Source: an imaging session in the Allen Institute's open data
# Strong gratings quieten upper visual cortex and change which cells are active

In this mouse, the excitatory neurons of upper primary visual cortex were more than twice as active during six minutes of blank grey screen as in front of strong moving stripes. The cells were far from blind: the direction of the stripes could be read from them on about nine trials in ten. What a strong stimulus did was change which cells were active. It suppressed a minority that fired freely on grey, and it recruited sharply tuned cells that were almost silent there. The handover took a fraction of a second, but the balance also shifted over minutes. Activity on grey was low at the start of the session, and one identical stimulus drew different responses depending on what had been shown around it.

## The circuit and the experiment

Layer 2/3 of primary visual cortex receives visual signals from layer 4 and the thalamus and sends its output to other cortical areas. Its excitatory pyramidal cells excite one another and are restrained by several kinds of inhibitory neuron. Two matter here. Somatostatin cells inhibit pyramidal cells, and VIP cells inhibit somatostatin cells. Other work has shown that VIP cells respond to faint gratings, that somatostatin cells respond to strong ones, and that layer 2/3 holds more pyramidal cells preferring low contrast than the deeper layers do (Millman and colleagues, eLife, 2020). No inhibitory cells were recorded here, so every statement about them below is an inference.

The animal was a 16-week-old female whose upper-layer excitatory cells, marked by the gene Cux2, made the calcium indicator GCaMP6f. A patch 400 µm wide was imaged at eight depths from 87 to 250 µm, about 9.5 times a second, for 63 minutes. The mouse watched passively. It shuffled on its wheel in bouts but hardly ran, exceeding 5 cm/s only 1% of the time.

Gratings drifted in one of eight directions for two seconds, with one second of grey between them and an occasional blank trial. In 14-minute contrast blocks, they drifted at one cycle per second (1 Hz) and ranged from 5% to 80% contrast. In equally long speed blocks, they were all at 80% and ranged from 1 to 15 Hz. A pair of blocks came first, then six minutes of grey, then a second pair.

Counting cells seen at several depths only once, there were 413 neurons. Activity is given as calcium transients per cell per minute; a transient probably marks a burst of spikes, and single spikes are mostly missed. Activity was very unequal, with 31 cells producing half of all transients. The account below concerns the 180 cells that produced at least ten.

These cells had the usual tuning. Of the 180, 114 distinguished among directions, and two-thirds of those preferred horizontal or vertical stripes. Of the 73 that were tuned in the speed blocks, 47 preferred the slowest drift.

## Strong gratings suppress the cells most active on grey

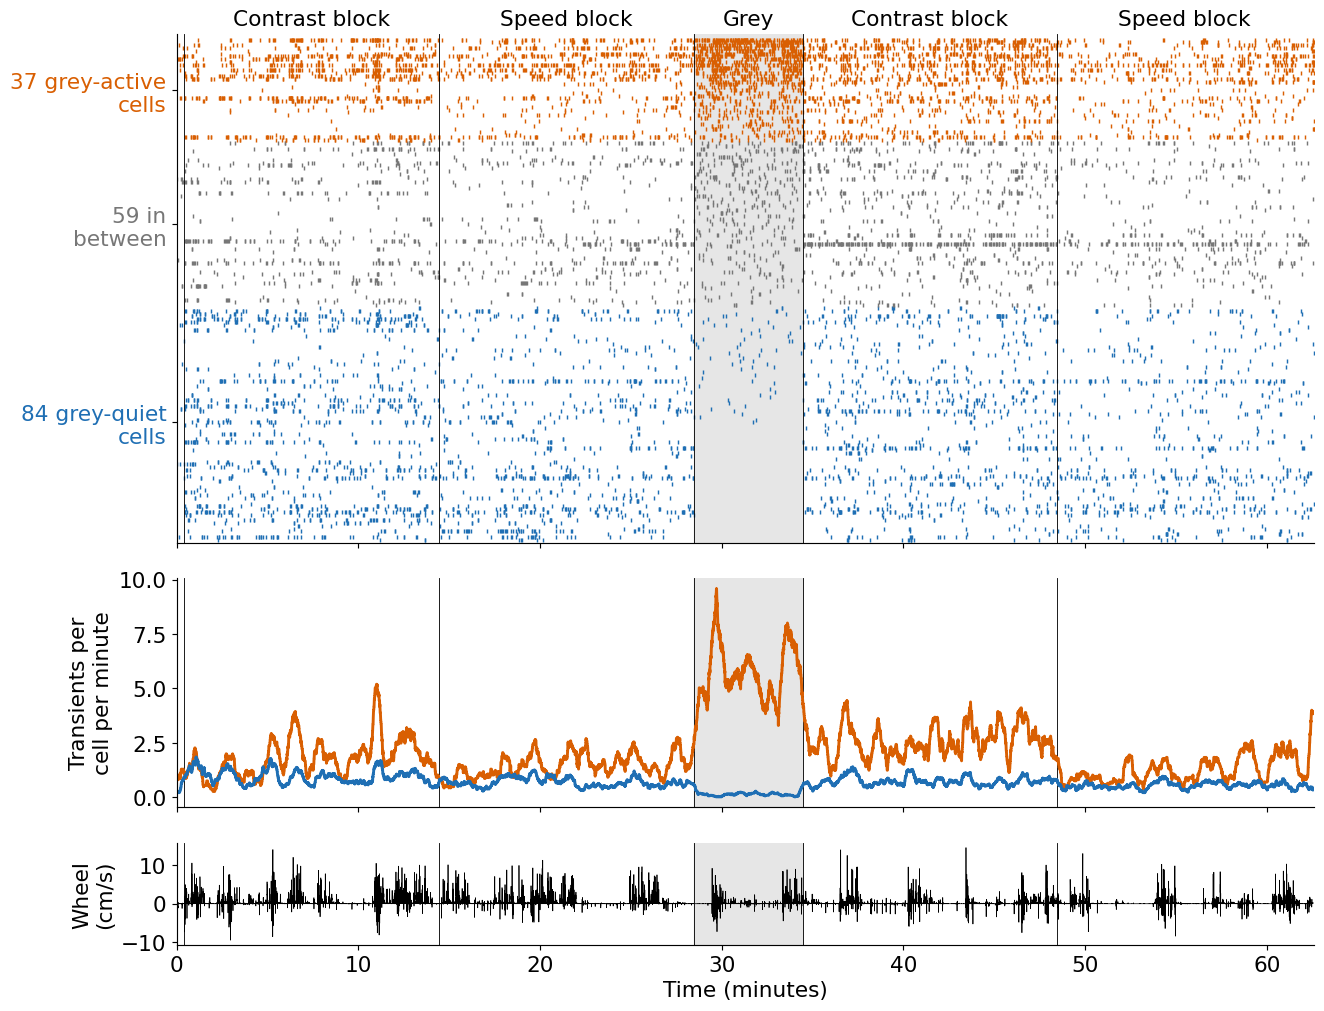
Each row in the figure is a cell, ordered by its activity during the long grey period, and each tick is a transient. The population averaged 1.59 transients per minute in that period, 0.67 during gratings of 80% contrast, and only 0.40 during the fast ones, at 4 to 15 Hz. Movement does not explain this: with the mouse still, the rates on grey and during strong gratings were 1.48 and 0.60. Grey was not always the busiest condition, however. Gratings of 5% contrast drew about as much as the long grey period (1.5), blank trials drew 1.1, and the brief grey before the first grating drew only 0.5.

Most of the activity in the long grey period came from 37 cells that gave at least two transients a minute, here called grey-active. They produced 74% of the transients on grey but only 18% of those during strong gratings. Their rate fell about tenfold, from 5.7 to 0.6, which left them about as active as the average cell, and 33 of the 37 lost more than half their activity. At the other end, 84 grey-quiet cells gave fewer than one transient every two minutes on grey, yet supplied 59% of the transients during strong gratings. The remaining 59 cells lay between, so these are the ends of a range and not proven cell types.

The neuropil, the mesh of axons and dendrites between cell bodies, also dimmed under strong, fast gratings. This suggests that the suppression extends well beyond the cells that could be picked out. The probable cause is that a large, strong grating recruits broad inhibition, which only cells with well-matched excitatory input can overcome. Cells that sit near threshold on grey have the most to lose. Calcium signals cannot distinguish this from a withdrawal of excitation.

## Contrast removes activity while adding information

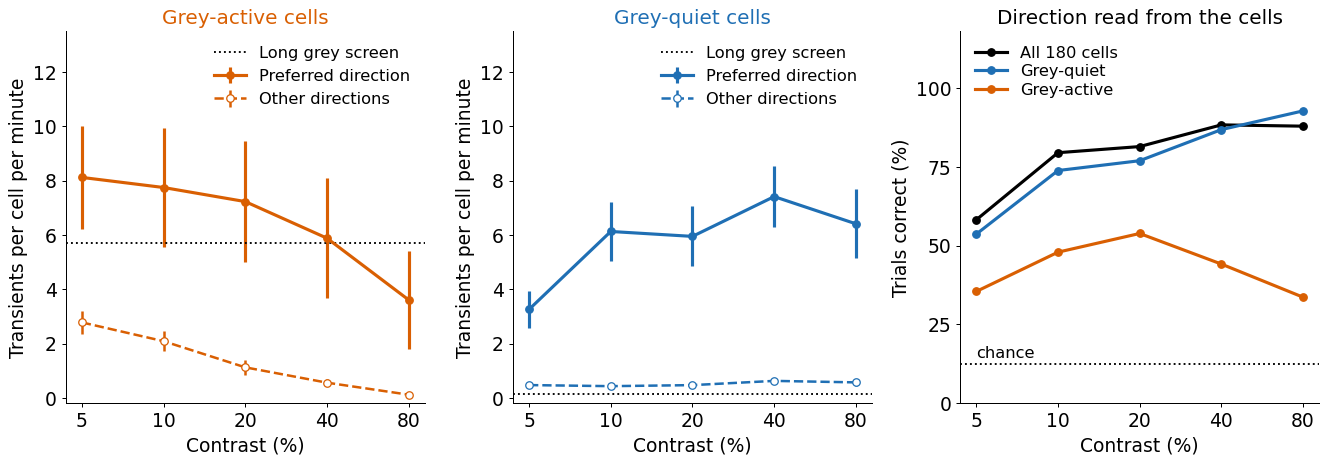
The grey-active cells were turned down step by step. Averaged over directions, they gave 3.5 transients per minute at 5% contrast, 2.8 at 10%, 1.8 at 20%, 1.3 at 40% and 0.5 at 80%. Thirty-two of them were more active at the lowest contrast than at the highest, and only one did the reverse. Across the population, the more a cell fired on grey, the more it favoured faint gratings (rank correlation 0.62). Of 26 cells with a reliable preference for low contrast, 19 were grey-active. Of 16 preferring high contrast, none was.

Part of this liking for faint gratings is simply spontaneous activity that has not yet been suppressed. On blank trials the grey-active cells gave 3.7 transients per minute, about the same as at 5% contrast. But faint gratings also steered them. At 5% they gave 8.1 for their preferred direction, identified from separate trials, and 2.8 for the others. At 80% the other directions fell to 0.12, and the preferred response survived in only a handful of cells, with three supplying most of it.

As a group, the grey-quiet cells were very sensitive. Their preferred direction drew 3.3 transients per minute at 5% contrast, 6.1 at 10% and hardly more at 80% (6.4). The plateau in the figure, however, is an average over cells with different best contrasts. The 57 most responsive divided about evenly when sorted on separate trials. Between 10% and 80% contrast, one half fell from 13.3 transients per minute to 4.2, while the other half rose from 4.6 to 12.9. Strong gratings therefore turned down many cells that had almost no spontaneous activity to lose.

Total activity fell with contrast while the message became clearer. Direction could be read correctly from the population on 58% of held-out trials at 5% contrast, 79% at 10% and 88% at 80%, against 12.5% by chance. The grey-active cells alone did best at 20% contrast (54% correct) and worse at 80% (34%). They were not the main carriers of faint stimuli, however. At 5% contrast they gave 35% correct, while the more numerous grey-quiet cells gave 54%.

This fits a circuit in which inhibition is relaxed for weak input and tightens as input grows, as the opposite contrast preferences of VIP and somatostatin cells would predict. On this reading, each cell peaks where inhibition begins to outgrow its excitation, and rising contrast passes the message from one set of cells to another.

## Some cells fire after fast motion ends

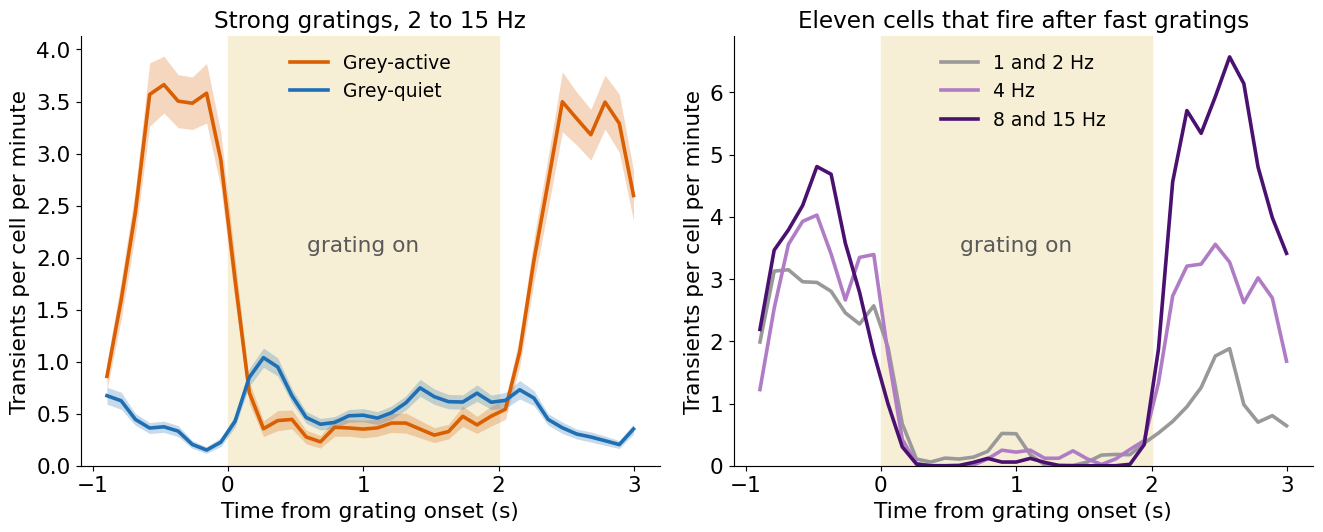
The grey-active and grey-quiet cells alternated within each trial. When a strong grating of 2 Hz or faster appeared, the grey-active cells fell from about 3.4 transients per minute to 0.5 within roughly 0.2 seconds. They stayed down for the whole stimulus and returned within half a second of its end. The grey-quiet cells moved the other way, but by less. For gratings of 4 to 15 Hz, the population as a whole was therefore more active in the gaps (1.06) than during the stimuli (0.40).

For most grey-active cells the return was only a partial recovery. It stayed below their rate on prolonged grey and depended little on the speed just shown. Eleven cells, only three of them grey-active, did something more specific. Across 218 presentations at 8 or 15 Hz, they produced 7 transients between them while the grating was on and 206 in the second after it vanished. Their rate in the gap rose with the preceding speed, from 1.1 per minute after 1 or 2 Hz to 3.0 after 4 Hz and 6.1 after 15 Hz. After the two fastest speeds, ten of the eleven exceeded their own rate on long grey.

About one such cell would be expected by chance. Cells picked out in the first speed block repeated the behaviour more weakly in the second, with 0.7 transients per minute after slow gratings and 2.2 after the two fastest. None of the eleven reliably distinguished the direction that had just been shown, and some kept firing for seconds when a blank trial prolonged the gap. They carry a trace of how fast the last grating moved, and little of which way it went.

A rebound from untuned inhibition is a plausible mechanism. The response could equally be inherited from cells earlier in the visual pathway.

## The same grating gains strength over minutes

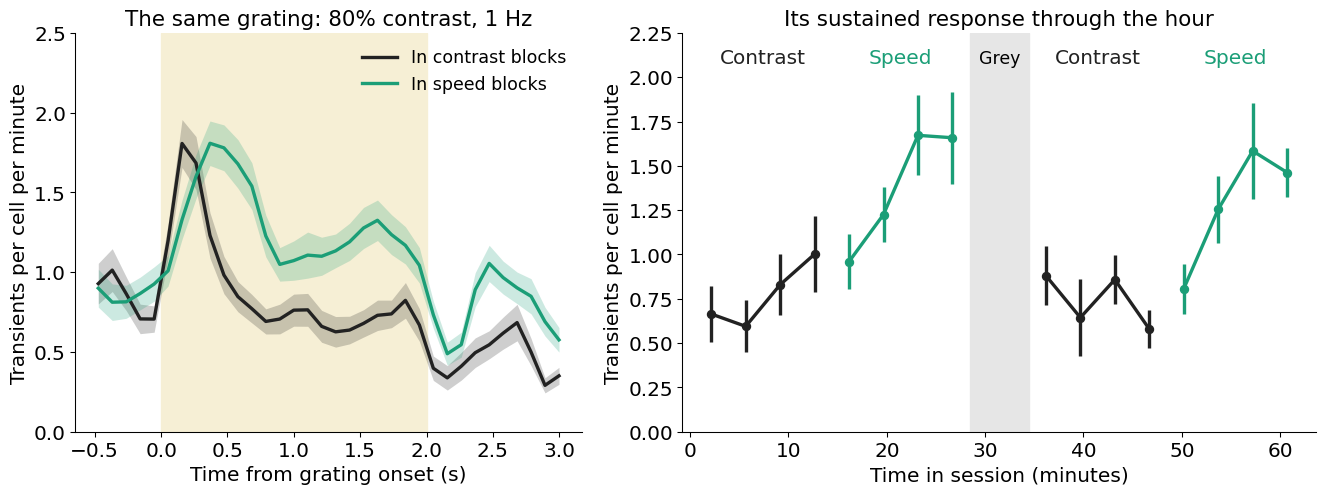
One stimulus, 80% contrast at 1 Hz, occurred in both kinds of block. In contrast blocks it was the strongest of a set of slow gratings, and the population answered with a brief burst that quickly collapsed. In speed blocks it was the slowest of a set of strong gratings, and the response started more gently and lasted. The opening burst depended on the previous trial. Over the first third of a second, the rate in contrast blocks was 2.0 transients per minute after a faint grating but 1.1 after a strong one, much as in speed blocks. Over the rest of the stimulus, the rate was 0.77 in contrast blocks and 1.31 in speed blocks, a gain of about 70%.

This sustained response went 0.79, 1.36, 0.74 and 1.26 across the four blocks, which steady drift in the recording cannot produce. The difference held when the mouse was still (0.62 against 1.34) and was smaller when it moved (0.9 against 1.2). It also held when the preceding stimulus was the same in both settings (0.57 against 1.14), so unlike the burst it was not a memory of the last trial. It accumulated slowly. Over successive quarters of a speed block the response averaged 0.88, 1.24, 1.62 and 1.57, and it climbed in both speed blocks. After the grey period it was back at its low level.

The gain was uneven. Ninety-six cells responded more in speed blocks and 42 less, but ten cells supplied three-quarters of the net increase, or about half when they were picked out on separate blocks. Grey-active cells doubled their rate during this grating and in the gap after it. Even so, they supplied only about a quarter of the increase, and the rest came from cells that fired less on grey.

Two explanations stand out. Adaptation in the visual cortex of anaesthetised mice is known to be strongest for the drift rate that caused it (LeDue and colleagues, Frontiers in Neural Circuits, 2013), so inputs tuned to 1 Hz may recover when that rate becomes rare. Alternatively, minutes of strong gratings may wear down inhibition. Over shorter times, many pyramidal cells are known to gain sensitivity during strong stimulation, under the control of somatostatin cells (Heintz and colleagues, Nature Communications, 2022). My guess is weakening inhibition, because the most suppressed cells gained even in the gaps. The blocks differed in both contrast and speed and came in a fixed order, and only the wheel reported arousal, so this session cannot decide.

## Activity on grey is changeable and only loosely shared

The grey-active cells had no fixed resting rate. In the 26 seconds recorded before the first grating, they gave only about one transient per minute, less than in any comparable stretch of the long grey period. On the few blank trials they gave about two in the first block and four to six in the later ones. They were also more active in the second contrast block than in the first (2.6 against 1.8). Their vigour on grey, and with it the size of the suppression, may therefore be partly an after-effect of prolonged stimulation, or of a change in arousal.

What these cells shared on grey was mostly the animal's movement, which came in two main bouts. Their strongest common fluctuation held 14% of their variance and followed wheel movement closely (correlation 0.78). The average correlation between two of them was 0.06, and only 0.015 when the mouse was still. Across the population, pairs with similar grating responses were barely more likely to fire together on grey (correlation of 0.06 between the two kinds of similarity). Among the grey-active cells, which fired enough for a fair test, the figure was 0.24, falling to 0.08 when the mouse was still. Movement aside, these six minutes of spontaneous activity bore only a weak resemblance to the patterns evoked by gratings.

Movement amplified whichever cells were already in play. On grey it raised the grey-active cells from 5.0 to 7.2 transients per minute and left the grey-quiet cells nearly silent. During gratings it raised the grey-quiet cells' responses by about half. This is what an arousal signal would do if it increased the gain of cells without being able to drive them by itself.

## Preference matters more than position

The grey-active cells were scattered among the others, with no detectable clustering. Orientation preferences were equally mixed: two tuned cells shared a preferred orientation 27% to 29% of the time at every distance. Overall tuning similarity had only a faint dependence on distance, falling from a correlation of 0.03 at 30 to 75 µm to under 0.01 beyond 250 µm. It did not depend on separation in depth.

Shared trial-to-trial fluctuations were weak and followed preference. Their correlation was 0.027 between cells preferring the same orientation and 0.004 between cells preferring perpendicular ones, with no reliable effect of distance. Five cells preferring the same direction, 70 to 240 µm apart, were an extreme case, with pairwise correlations of 0.37 to 0.78. These fell to between 0.07 and 0.53 when the mouse was still. Common changes in arousal probably explain much of this, perhaps helped by the stronger connections known to link similarly tuned cells.

The mixture of cells did change with depth. Direction-tuned cells made up 17% of all neurons at 87 to 125 µm, 25% at 156 to 175 µm and 37% at 212 to 250 µm. Much of this was because more of the deep cells were active at all, about half against a third at the top. Grey-active cells made up 34% of the active cells in the top group and 13% in the bottom one, although as a share of all neurons they differed little (11% and 7%). Deeper cells may receive more tuned drive from layer 4. Differences in how easily cells are detected at each depth could also contribute.

## The brightest cells are nearly silent or very active

Ten cells were 8 to 16 times brighter at rest than is typical for their depth, and they lacked the dark nucleus normally seen with this indicator. They fell mostly at two extremes. Five, all within 125 µm of the surface, gave only three to seven transients in the whole hour. Four gave more than 200 each and were among the most active cells on grey. Their transients took 0.7 to 1.1 seconds to fall by half, against 0.28 seconds for a typical cell.

These four were not firing at random. One gave 58 transients in six minutes of grey and just three in 22 minutes of strong gratings. Another answered its preferred direction on three-quarters of trials at 5% contrast, but on only 3 of 28 trials at 80% and the same speed.

Indicator in the nucleus is a known correlate of poor cell health (Dana and colleagues, PLoS One, 2014), and a heavy load of indicator would slow the transients. The bright cells are therefore both a curiosity and a warning. Among active cells more than three times brighter than typical, 60% were grey-active, against 14% of the rest. Bright cells reveal their transients more easily, and the indicator may also have changed their excitability. They exaggerate the main result but do not create it. Without them the population still fell from 1.17 transients per minute on grey to 0.65 during strong gratings, and the 22 remaining grey-active cells fell from 5.2 to 0.3. No more than 13 of the 180 cells began a transient in any one half-second interval. There was thus no sign of the large synchronous discharges reported in some mice carrying this indicator gene, although those often spare visual cortex (Steinmetz and colleagues, eNeuro, 2017).

## What this session adds

In one mouse on one day, a fifth of the active excitatory cells in upper visual cortex carried most of the activity on a blank screen in mid-session, and strong gratings suppressed them about tenfold. Knowing how much a cell fired with no stimulus went a long way towards predicting how it would treat contrast, although even the quiet cells divided between faint and strong gratings. The response to a strong slow grating also depended on the preceding several minutes. That inhibition governs both effects is a plausible reading from other work. Whether the grey-active cells are a lasting class, or a role that different cells take up on different days, remains unknown.

